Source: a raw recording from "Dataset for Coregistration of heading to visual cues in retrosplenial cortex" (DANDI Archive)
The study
Awake mice are head-fixed under a two-photon microscope inside an air-floated circular chamber with visual cues on its wall. A motor turns the chamber and the mouse walks along with the floor, so its heading relative to the cues changed while its head stays still. The authors ask how retrosplenial cortex aligns the sense of heading with visual landmarks.

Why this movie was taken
It is one of many recordings made to relate activity to heading; it was not chosen for what it shows and may be uneventful. Female mouse SKKS091 (TITL-GCaMP6s, Slc17a7-Cre); excitatory cell bodies and neuropil express GCaMP6s, which brightens when a neuron fires. One fluorescence panel, 1.82 µm per pixel (about 690 µm across). The 53.7 s excerpt has 180 frames, 0.3 s apart, each averaging 3 raw frames, with 2x2 binning, light smoothing and fixed contrast; no motion or bleaching correction. Chamber still 0.0 to 3.8 s (heading about 76°), then turning at about 19°/s from 3.9 s to the end; back at the starting heading at 22.7 and 41.2 s. Whether the lights were on is not recorded. The picture may be rotated or mirrored.

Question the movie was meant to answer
Does the activity of retrosplenial neurons vary with the mouse's heading relative to the chamber, and if so, how?

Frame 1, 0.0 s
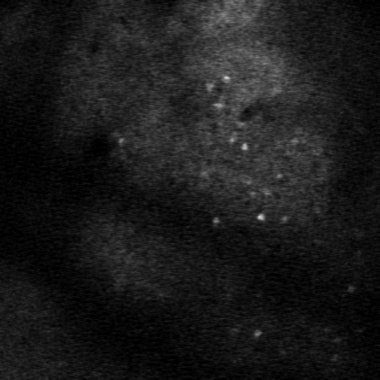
The excitatory neurons of retrosplenial cortex sit where two streams meet: head-direction signals, arriving largely through the anterior thalamus, and visual signals about landmarks. From other work, some of these neurons fire over a preferred range of headings, and visual cues help anchor that preference. Here the head never turns, so the vestibular organs should report almost no rotation; the moving wall cues, if lit, and the mouse's own stepping are what could update its heading. When a neuron spikes, calcium enters and GCaMP6s brightens quickly, then fades over a second or more, so each signal trails the firing and, during rotation, would be smeared over tens of degrees.

The chamber is still at about 76°, and the population looks sparsely active. Roughly a dozen compact cell bodies stand out, most of them in the best-lit patch of tissue, above a diffuse haze of neuropil, the mixed signal of many dendrites and axons. Broad dark bands and small dark holes are probably the shadows and lumens of blood vessels, so silence there cannot be trusted. One frame cannot separate recent firing from high resting indicator. A heading-tuned cell should brighten at the same heading on each turn, about every 18.5 s.

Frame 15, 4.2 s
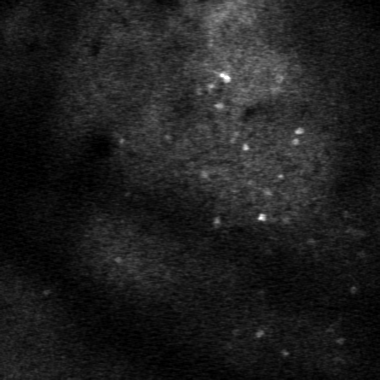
Many neurons join in as the chamber starts to turn, more likely because of the start itself than the new heading, which has moved only about 6°. From 3.0 to 4.2 s, 14 of about 32 lit cells brighten and 4 dim, and by 3.9 s the neuropil haze is rising too. A cell touching the brightest soma lights up between 3.6 and 4.2 s along with a thin process, probably a dendrite. Another climbs beside an already visible cell at the far side of the best-lit patch, and faint somata emerge in the dimmer tissue. GCaMP6s rises within a few hundred milliseconds, so most of these cells probably fired around motion onset. The far-side newcomer, however, took its first step up at 3.0 s, before the chamber moved, so the start cannot be its only drive. Wall motion, the first steps, motor sound or arousal could each contribute; a small focus shift as the mouse moves could also reveal cells.

Firing also varied while heading was fixed. The brightest soma strengthened by 0.9 s, dipped near 2.7 s, then recovered, and two others peaked near 2.1–2.7 s before fading. Heading therefore cannot be the only drive. If the onset cells are tuned near 76–82°, they should brighten again near 23 and 41 s, without a new start.

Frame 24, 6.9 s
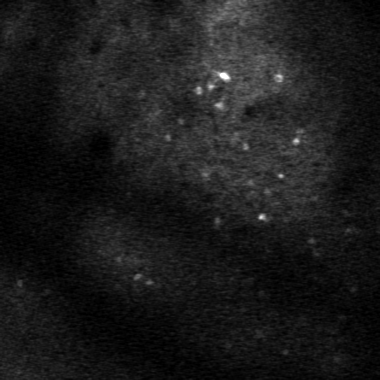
Different neurons take over as the turn proceeds, on top of a broad rise that began with motion and sags by 6.9 s. A cell near the edge of the best-lit patch starts brightening at about 4.2 s and is strong by 4.8 s, about 17° into the turn. It holds to 6.0 s, then dips; its ring shape fits GCaMP6s in cytoplasm around an unlabelled nucleus. A neuron beside the brightest pair follows between 5.4 and 6.0 s, roughly 30–40° into the turn. Two cells in the separate dim patch also emerge. From 6.0 to 6.9 s, 14 of about 34 lit cells dim and only one brightens while the haze drops by about a seventh, so the ring-shaped cell's dip, and the fading of faint outlying somata, may be partly shared.

At the far side of the best-lit patch, the onset cell dims steadily from 4.8 s while its close neighbour brightens, so a shared focus shift or arousal alone cannot explain the sequence. Staggered firing is what heading tuning would produce, but also visual cues, steps or chance. The brightest pair and process stay lit through about 57° of turning, suggesting sustained or broad drive. If tuned, the ring-shaped cell should return near 23–24 s, the later neuron near 24.8 s.

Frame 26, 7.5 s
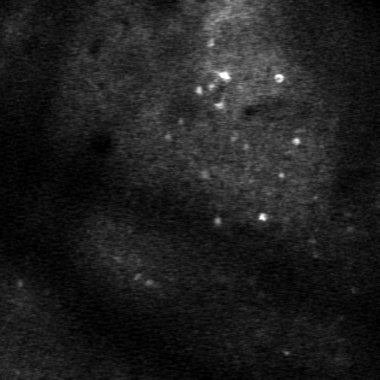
The population partly rebounds about 57–68° into the turn, more as a shared upswing than as a new tuned subset. Nine of about 30 lit cells brighten and two dim from 6.9 to 7.5 s, while the neuropil haze across the field gains about 14%, recovering most of what it had just lost. Beyond the brightest pair, a cell faint at 6.9 s is clear by 7.5 s; it was already lit near 4.5–5 s, so this is a second rise. The ring-shaped neuron at the patch edge, the same cell that rose near 4.8 s, brightens in both steps and nearly regains its 6.0 s level, as if new spikes added calcium before the indicator had cleared. A single narrow preferred heading explains that less well than repeated bursts or broad drive.

A far-side neuron and two cells at the patch margin also strengthen by 7.5 s, while the onset cell on the far side stays low. The haze rises in separate patches together, which suggests shared network activity or arousal, though brain movement could contribute. If the cell beyond the pair is nevertheless heading-tuned, it should return near 26 s and 44–45 s.

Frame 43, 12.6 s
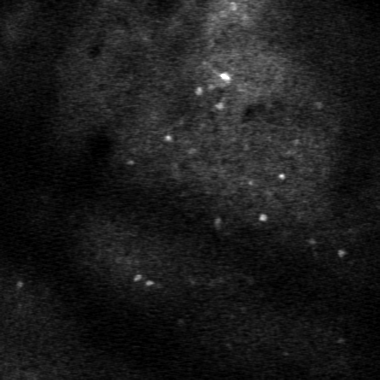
The active set keeps changing as the turn goes from about 70° to 169°, and each cell follows its own time course. The ring-shaped neuron is already dimmer by 8.4 s, falls to less than half by about 9.9 s and is nearly lost by 12.6 s, as expected if firing largely stopped and calcium was cleared. Its activity falls in a limited stretch of the turn, so broad tuning is still possible. A far-side neuron fades more slowly, mostly between 9.9 and 10.8 s. The steady mid-patch soma also sinks almost out of sight.

The pair in the separate dim patch climbs to a peak near 11–12 s, about 140–155° into the turn, having risen in steps since the start, so it sums activity over a wide range of headings. A cell deeper in the best-lit patch strengthens by 9.3 s and stays lit, while an outlying neuron in dimmer tissue brightens strongly between 10.5 and 11.7 s, up to about 150° into the turn. Another cell brightens near 8.4 s, dims, then recovers by 11.7–12.6 s, which one narrow preferred heading does not explain. The brightest soma stays lit throughout, consistent with sustained firing or high resting fluorescence. If tuned, the ring-shaped cell should peak near 26 s and the outlying cell rise near 30 s.

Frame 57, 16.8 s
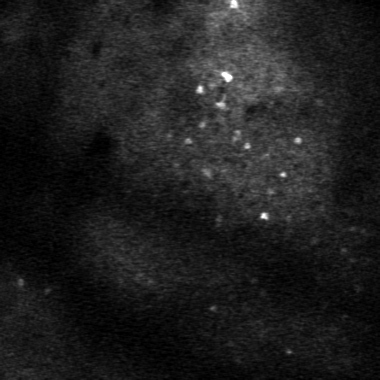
Firing passes to another subset as the turn goes from about 169° to 250°, with cells still entering and leaving one by one. The pair in the separate dim patch, a cell near the best-lit patch's edge and the outlying neuron lit since 11.7 s all fade, losing roughly 60–75% of their signal by 16.2 s, as expected when firing drops and calcium is cleared. The outlying cell was thus active over only part of the turn.

The strongest newcomer sits at the patch's near end: it peaks near 13.8 s, about 190° into the turn, fades, and fires again by 16.8 s. Two peaks about 55° apart in one pass do not suit a single narrow preferred heading. Inside the patch, a cell below the brightest group emerges from about 14.4 s and is only slightly weaker at 16.2 s; the mid-patch soma that had sunk climbs back and is clear by 16.2 s; another becomes distinct only at 16.8 s. This stagger would suit neurons tuned to successive headings, but one pass cannot exclude time, stepping or arousal. Several already lit cells also brighten together at 16.8 s as the haze rises and the tissue shifts slightly, so shared drive or a focus change could contribute there. If tuned, the cell below the group and the mid-patch soma should return near 33 and 35 s.

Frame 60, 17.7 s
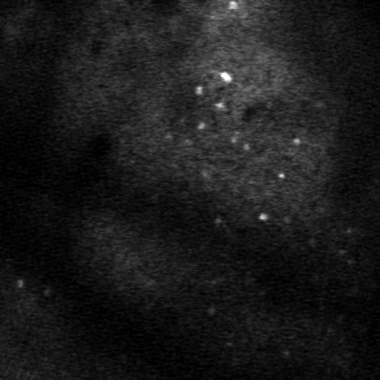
Many of the visible neurons dim together as the turn goes from about 250° to 268°, so this looks more like a shared decline than another handover between tuned cells. From 16.8 to 17.7 s, 15 of about 31 lit neurons weaken and only one brightens, including the mid-patch cells, the bright cell at the margin and the near-end cell. The neuropil haze falls by about a seventh at the same time, in separate tissue patches alike. Reduced shared drive fits this well. The tissue also moves by about 2–3 µm, and fine processes beside the brightest pair change sharpness, so a change of focus may contribute, as it may have done at 16.8 s.

The cell below the brightest group briefly goes the other way: it steps up at 17.1 s, about 254° into the turn, then declines only slowly. It had already been lit since about 14.4 s, so this is a second rise within one active period of at least 60°, not a response to a new heading. If heading drives it, it should be active again from about 33 to 36 s.

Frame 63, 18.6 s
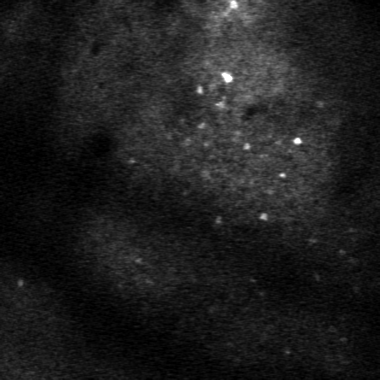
One neuron on the far side of the best-lit patch starts firing strongly on top of a shared rebound. It is steady to 18.0 s, brighter at 18.3 s and among the brightest somata by 18.6 s, doubling in two frames. This climb fits calcium building up over a run of spikes, starting about 270–280° into the turn. It is the same neuron that first brightened near 6 s, 34–40° into the turn, so it already has two active headings on one lap. If heading drives this second episode, it should rise again near 36.7 s.

Its surroundings are not quiet: 20 of about 34 lit cells brighten between 18.0 and 18.6 s and none clearly dims, while the haze rises by a fifth across the field. The far-side neuron's increase is much larger than that of a bright cell nearby, so shared drive or refocusing alone would hardly produce it. Several faint outlying somata and the near end of the patch are better read as part of the shared rise. The recovery so soon also makes the dimming at 17.7 s look like a swing in common drive or focus rather than simple calcium clearance.

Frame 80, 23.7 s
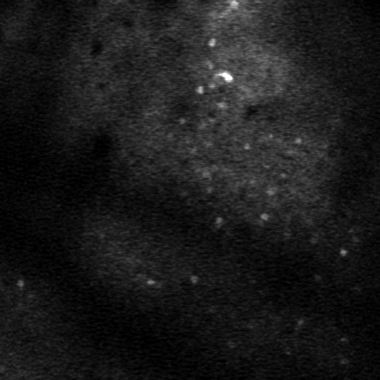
The first lap closes at 22.7 s with another handover, giving the first test of whether activity repeats with heading, and the onset cells mostly fail it. The far-side neuron that lit up when motion began stays dark through 23.7 s, the ring-shaped neuron does not return near 23–24 s, and the soma beside the large dark hole, lit at this heading at 0 s, is dark too. This favours the start itself, or chance, over tuning for the onset group.

The strongly firing far-side neuron weakens unevenly from 20.4 s and is faint by 23.7 s, while a neighbour that had flashed near 18.9 s is gone sooner. A neuron beyond the brightest pair, quiet since about 9 s, lights up by 21.0 s, about 30° before the original heading, and peaks near 22.8 s; its first-lap peak came near 75°, so the two do not match. The thin process beside the pair is back by 21.0 s, though it comes and goes with probable focus shifts. In the dim patch, one of the two cells active on lap one re-emerges by 22.8–23.4 s, roughly where it first rose, and a cell beside the patch joins it; this is weak support for heading tuning. By 23.7 s, 19 of about 44 lit cells dim as the haze falls by 15%, a shared change. The ring-shaped cell's later peak, near 26 s, remains to be tested.

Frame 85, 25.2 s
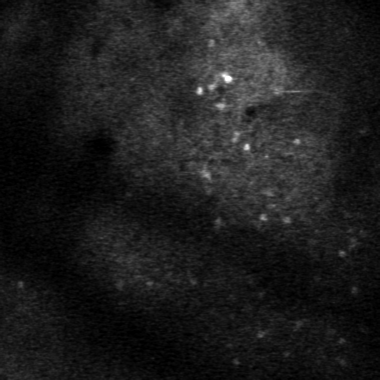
Another small set of neurons takes over as the second lap goes from about 19° to 48° past the starting heading. The mid-patch soma, faint at 23.7 s, climbs through 24.9 and 25.2 s, as expected if calcium accumulates over several spikes. A weaker neighbour appears beside it by 24.9 s, as does a cell at the patch margin. Meanwhile the process beside the brightest pair is lost from view, and the neuron beyond the pair and the near-end cell fade. Cells entering and leaving are nearly balanced, 16 against 12 of about 40 lit.

The neuron flanking the pair has been lit for most of the turn. It is slightly dimmer near the predicted 24.8 s and brighter again at 25.2 s, so it gives no clear return, and the vanishing process suggests a focus shift as well. The two cells in and beside the dim patch fade by 25.2 s, though activity there lasted far longer in the first lap; this weakens my earlier reading of them as a repeat. The mid-patch soma was fading at this heading on the first lap, so its climb is not a repeat either. A new thin line at the patch border could be an active neurite, but it lies exactly along the scan direction, so I would not count it. If tuned, the mid-patch soma should rise again near 43 s.

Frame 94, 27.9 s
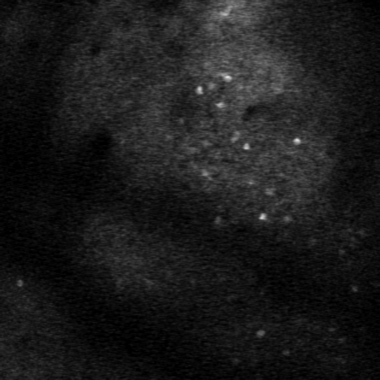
Two neurons raise their activity while the brightest soma winds down, as the second lap goes from about 48° to 100° past the starting heading. The far-side neuron in the best-lit patch climbs from 26.1 s to a plateau at 27.0 s, and a margin cell strengthens mainly by 27.0 s, about 83° round. On the first lap the same far-side neuron climbed at 34–40°, so this return comes roughly 30–40° late, and it had also fired strongly at about 270–330°; broad or state-dependent drive fits better than one preferred heading. The margin cell was bright through most of the first lap, so its rise is no test. I see no clear return of the ring-shaped cell near 26 s.

The brightest soma holds until about 26.7 s, then fades by more than a third by 27.9 s, at a rate that fits calcium clearance. Its high resting brightness therefore looks less likely than sustained firing, but it stayed lit at this heading last lap, so heading alone does not explain it. The haze also drops by 15% and 16 of about 36 lit cells dim between 27.0 and 27.9 s, so part of the fade is shared. The far-side and margin cells should rise near 45 s if tuned.

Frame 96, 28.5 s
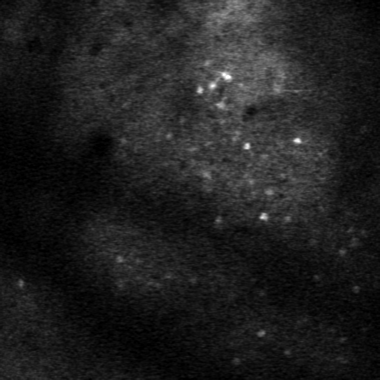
Many lit cells recover together about 101–112° into the second lap, with one soma standing out. The soma between the brightest pair and its neighbour is faint at 27.9 s, barely changed at 28.2 s and twice as bright at 28.5 s, with a thin process running toward the pair. Such an abrupt, outsized rise fits spikes within the last few hundred milliseconds, though the new process also suggests refocusing. In the same step 14 of about 37 lit cells brighten and three dim, including the pair, the mid-patch soma and the far-side neuron, and the haze jumps by about 16% in separate patches. A shared burst of drive, perhaps with a slight depth shift, therefore accompanies the local event.

The brightest soma regains only part of what it lost since 26.7 s, so its decline may be partly real clearance and partly the shared dip. If this is the same process seen before, it has appeared at several headings, so one narrow preference fits poorly.

A soma also emerges in the dim patch. The margin cell dips at 28.2 s and returns with the rest, so that change is not a reliable response. If tuned, the newly bright soma should return near 47 s.

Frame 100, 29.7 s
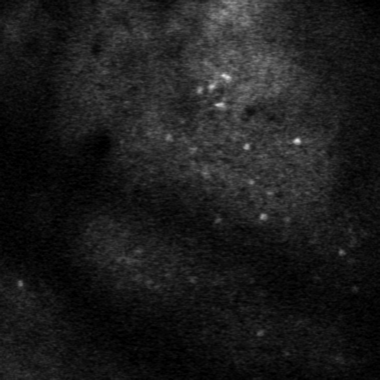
Activity winds down again about 113–136° into the second lap, across much of the field rather than in one local group. From 28.5 to 29.7 s, 18 of about 32 lit cells dim and three brighten as the haze falls by a tenth. The brightest pair, the soma that lit up at 28.5 s and their neighbour lose brightness in small steps, and the process linking soma to pair is hard to see by 29.1 s. Gradual loss over about a second fits calcium clearance after a shared burst, though a focus shift may contribute. The far-side neuron stays bright apart from a small dip.

The cell just below the group becomes modestly brighter and more compact by 29.4–29.7 s. That could be new firing, but its changing outline also suggests a different depth. The dim-patch soma fades, so its activity was brief.

The outlying cell brightens briefly near 28.8 s, about 118° round, to a bit over half its first-lap peak, somewhat before its matching heading near 30.3 s. Because it does so with the shared burst, it is weak evidence for a return.

The border line vanishes together with the structure at its end, so dismissing it as a scan artifact was too firm; it may be a neurite.

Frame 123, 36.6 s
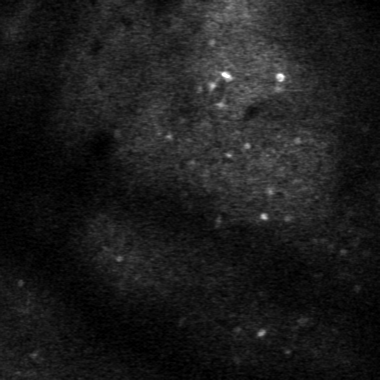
Firing moves to a new subset as the second lap goes from about 136° to 270°, and the heading predictions mostly fail. The far-side neuron active since 26.1 s stays bright to 32.4 s, then fades and is faint by 35.1 s, so it was active over a limited stretch of the turn. The ring-shaped neuron at the patch edge then returns strongly: it rises between 34.5 and 35.1 s and peaks near 36.3 s, about 230–265° round. It lies in the same place, has the same ring shape and reaches nearly the same brightness as on the first lap, when it was active from about 6° to 110°. The same neuron thus fires at two headings far apart, which speaks against a fixed heading preference.

The margin cell and an outlying soma also strengthen by 35–36 s. One mid-patch cell strengthens by 32.1 s and another emerges from 34.2 s, but neither lies where the cells predicted for 33 and 35 s were: the one below the brightest group stays dark and the mid-patch soma changes little. No outlying cell rises strongly near 30 s. The first lap's strong far-side cell is faint at 36.6 s, just before its predicted return. The brightest pair recovers by about 31 s and persists, so its dimming at 29.7 s was brief.

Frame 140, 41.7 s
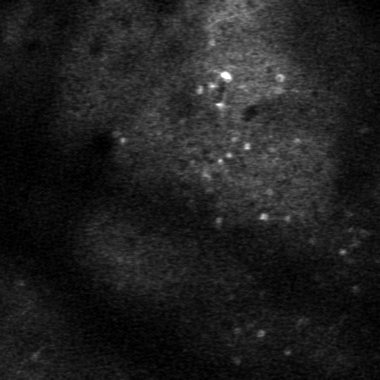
Another handover carries activity through the end of the second lap, from about 270° round to 10° past the starting heading. The ring-shaped neuron declines slowly: it is still strong at 39.6–40.5 s, about 330–345° round, and drops to roughly half its peak only by 41.1–41.7 s, as expected if firing tapers off and calcium is cleared. Some cells dip near 38.4 s as the haze sags and then recover. The first lap's strong far-side cell does not return near 36.7 s or later in this lap, so that prediction fails.

The cell flanking the brightest group rises by 37.5 s and largely persists. A mid-patch soma is active around 39.9–40.8 s, then fades. A soma beside the large dark hole appears by 40.8 s and is bright by 41.4 s. It was lit at this heading at 0 s, but dark when the first lap closed at 22.7 s, so it has returned on only one of two passes.

Near the starting heading at 41.7 s, two small mid-patch cells strengthen and the soma below the pair sharpens with its process, without a new start; refocusing could contribute to the latter. One of the small cells was dark on both earlier visits to this heading and the other very faint. Against repetition, no dim-patch soma returns.

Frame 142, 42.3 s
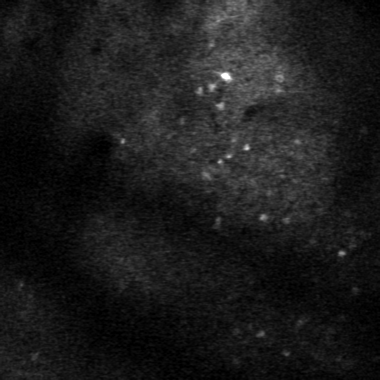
The population mostly carries over its activity through about 10–21° into the third lap, and the clearest changes look more like a small depth shift than new firing. The soma below the brightest pair loses its bright, flattened core and becomes a dimmer, rounder body, while the thin process linking it to the pair fades and is gone by 42.3 s. Calcium clearance could dim both, but the nearby dark vessel profile also narrows, and the vessel carries no indicator signal, so refocusing is probably involved. That makes the sharpening of this soma at 41.7 s weaker evidence for a response at the starting heading.

The ring-shaped neuron at the patch edge dims again, and a faint soma on the opposite side of the patch appears by 42.0 s. The two small mid-patch cells persist with little change, and a brighter neighbour dips and recovers, so none of them marks a clear new response. The mid-patch soma's test, near 43 s, is still ahead.

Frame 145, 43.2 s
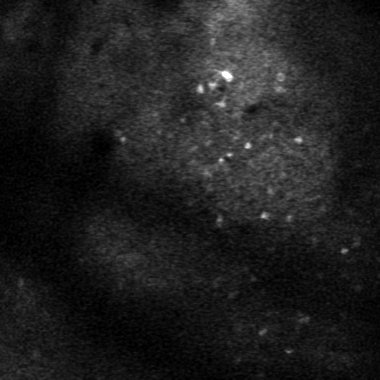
The far-side neuron in the best-lit patch becomes active about 33–41° into the third lap, and it gives the clearest evidence of new firing here. It is faint at 42.6 s, stronger at 42.9 s and bright by 43.2 s, as expected if calcium builds up over several spikes. The haze rises by 18% at the same time and 16 of about 37 lit cells brighten, most only regaining their earlier level, so shared drive or refocusing alone poorly explains this cell's larger rise. The same neuron climbed at 34–40° on the first lap and at 65–83° on the second, so it starts within a similar sector each time. But it also fired strongly around 270–330° on the first lap, which a single heading does not explain.

The neuron flanking the brightest pair also strengthens at 43.2 s. It rose at a similar heading on the first lap but was already lit through this stretch on the second, so it is not a third repeat, and neighbouring processes sharpen in the same frame. The mid-patch soma is modestly brighter at 42.9–43.2 s, close to its predicted time and in step with the shared rise; on the first lap it was fading at this heading, so its support for tuning is weak.

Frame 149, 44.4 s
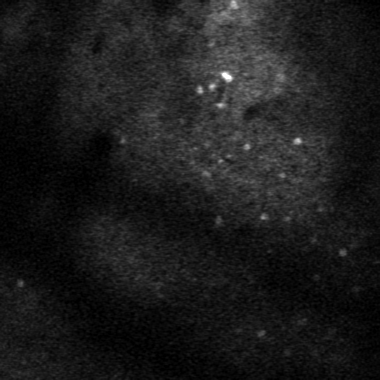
The mid-patch group is winding down about 39–62° into the third lap, while a few other neurons become more active. The two small mid-patch cells and the mid-patch soma beside them fade in steps from 43.2 to 44.4 s, a rate that fits calcium clearance, so the soma's modest rise near 43 s was brief, whereas it stayed bright for more than two seconds after the matching heading last lap. Several outlying cells fade as well: 20 of about 37 lit cells dim and four brighten as the haze falls by a tenth. The ring-shaped neuron at the patch edge loses its crisp outline by 43.8 s while the vessel profile changes shape, so a depth shift probably contributes.

Against that trend, the far-side neuron dips with its neighbours at 43.8 s, then is at its brightest of the interval at 44.4 s, which suggests continued firing; its active period now reaches the heading at which it climbed last lap. A soma at the patch's near end strengthens clearly, as does a cell deeper in the patch, though refocusing could help reveal them. The margin cell fades rather than rises, ahead of its test near 45 s.

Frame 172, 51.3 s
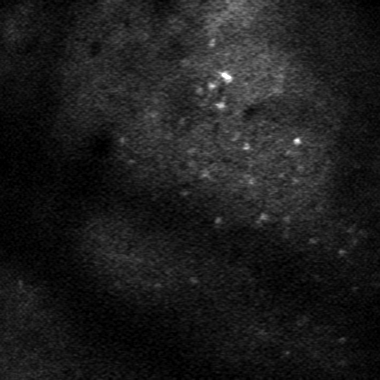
Another changing set of neurons fires as the third lap goes from about 62° to 196°, and sustained activity now looks clearer than sharp heading preference. The far-side neuron dips near 45.6–45.9 s, then strengthens in steps to 47.4 s and stays bright at 51.3 s. The same neuron was active from roughly 65° to 200° on lap two and from 34° to 115° on lap one, so a shared sector gives modest support for broad tuning, although start and end differ each time.

The ring-shaped neuron brightens weakly at about 85–100°, then fades, at about half its earlier strength. Cells deeper in the patch are active around the same time, faint dim-patch somata appear briefly, and the neuron beyond the brightest pair peaks near 48.6–49.2 s, well past its heading on either earlier lap. The mid-patch soma nearly disappears at 46.8 s and recovers by 50.1 s.

Two predictions fail: the margin cell falls instead of rising near 45 s, to almost nothing by 49.2–49.5 s, and the soma between the brightest pair and its neighbour is dim near 47 s, recovering only by 50.1 s. The soma below the pair dims and resharpens with it, so refocusing may contribute, but the flanking neighbour fades by 51.3 s, against that trend.

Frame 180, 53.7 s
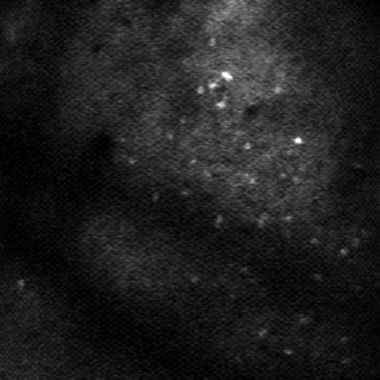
The population adds a few active cells on top of persistent ones as the third lap goes from about 196° to 242°. Around 52.5 s, 14 of about 37 lit cells brighten and one dims as the haze rises by a tenth; small mid-patch cells appear and a soma lights up beside the dark vessel profile. Since these rise almost together just after a dimmer frame, and the vessel profile changes shape, shared drive or refocusing is more plausible than separate tuned responses. The neuron flanking the brightest group recovers gradually to 53.7 s. The margin cell stays low, and an outlying soma appears by 53.4 s, near the heading of last lap's outlying rise.

The far-side neuron stays bright throughout. On the last lap the same neuron was faint by about 220–247°, which weakens my support for broad tuning. The ring-shaped neuron, at its strongest near this heading last lap, is dark.

Activity clearly varies during rotation, but three laps show no cell reliably tied to heading: across about 97 cells, heading explains no more of the activity than expected for slowly varying signals unrelated to it. More laps would be needed to find a tuned minority.

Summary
Retrosplenial excitatory neurons combine head-direction input with visual and self-motion signals. With the head fixed, only wall cues, if lit, and stepping could update heading. GCaMP6s reports firing with a delay of up to a second or more. While the chamber was still (0–3.8 s), a few scattered neurons were lit and some varied. As motion began, cells brightening far outnumbered those dimming (23 against 5 around 3.3–5.7 s), among the largest net rises of the recording, when heading had barely changed; at least one had begun rising at 3.0 s. Small, changing subsets were then active through two full turns and two-thirds of a third. Episodes ranged from about a second to many seconds: the ring-shaped neuron was active at about 4–10 s and again at 35–41 s, and the far-side neuron in several long bouts, the last from about 46 s to the end. Groups also dimmed and recovered together within about a second, around 17.7, 27.9–28.5 and 42.6 s, with swings of 10–20% in the neuropil haze. Shared drive and brain movement both probably contribute.

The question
Partly: activity changes during rotation, but heading tuning is not shown. Across about 97 cells, activity on lap two resembled lap one no better than chance (median correlation −0.10; laps two and three −0.06). Laps one and three agreed weakly (0.18), but matched better when misaligned by 30–60°. With shared swings removed, heading explained about 20% of the variance, the same as for matched random signals. The clearest counterexample is the ring-shaped neuron: strong at about 6–110° into lap one, 230–345° into lap two, and only weakly near 90° on lap three. The soma beside the large dark hole, lit near the starting heading at 0.0 and 41.7 s, was dark there at 22.7 s. The onset cells on the whole did not return together at that heading. Most timed predictions failed or stayed ambiguous. In mouse retrosplenial recordings from other work about 10% of neurons were classic head-direction cells [PMC8823706], so a tuned minority could escape so few laps. Constant rotation, unknown lighting, stepping, arousal and time remain alternatives.

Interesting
1. The brightest neurons ring a small dark profile, probably a vessel, linked at times by a thin process (16.8, 41.7 s). Their time courses diverge: one sinks near 18 s while the brightest soma is near its maximum. They are therefore probably separate perivascular neurons rather than parts of one cell. Their persistent brightness could mean sustained firing or high indicator level. Moderate confidence that they are separate, low for the cause; test with a vessel dye, a z-stack and a calcium-independent marker.

2. Many cells and the neuropil haze rise and fall together within about a second, in separate tissue patches and even before the chamber moves. Arousal or stepping may modulate the whole network; the haze also tracks small tissue shifts, so brain movement is part of it. The joint change is clear, its neural origin uncertain. In two other recordings of this mouse, the start of rotation was a less exceptional moment, so the onset surge here may partly be such a swing. Test with pupil and paw tracking, a static red label and volumetric imaging.

3. The far-side neuron is faint at the starting heading at 0.0 and 41.7 s but moderately bright at 22.7 s. It was active at about 34–115° and 270–350° of lap one, 65–200° of lap two, and most of 41–243° of lap three. The overlap near 65–115° leaves room for broad tuning with variable gain, but behavioural state fits as well. Low confidence; test with many laps in both directions, pauses at several headings, cue rotation and darkness.

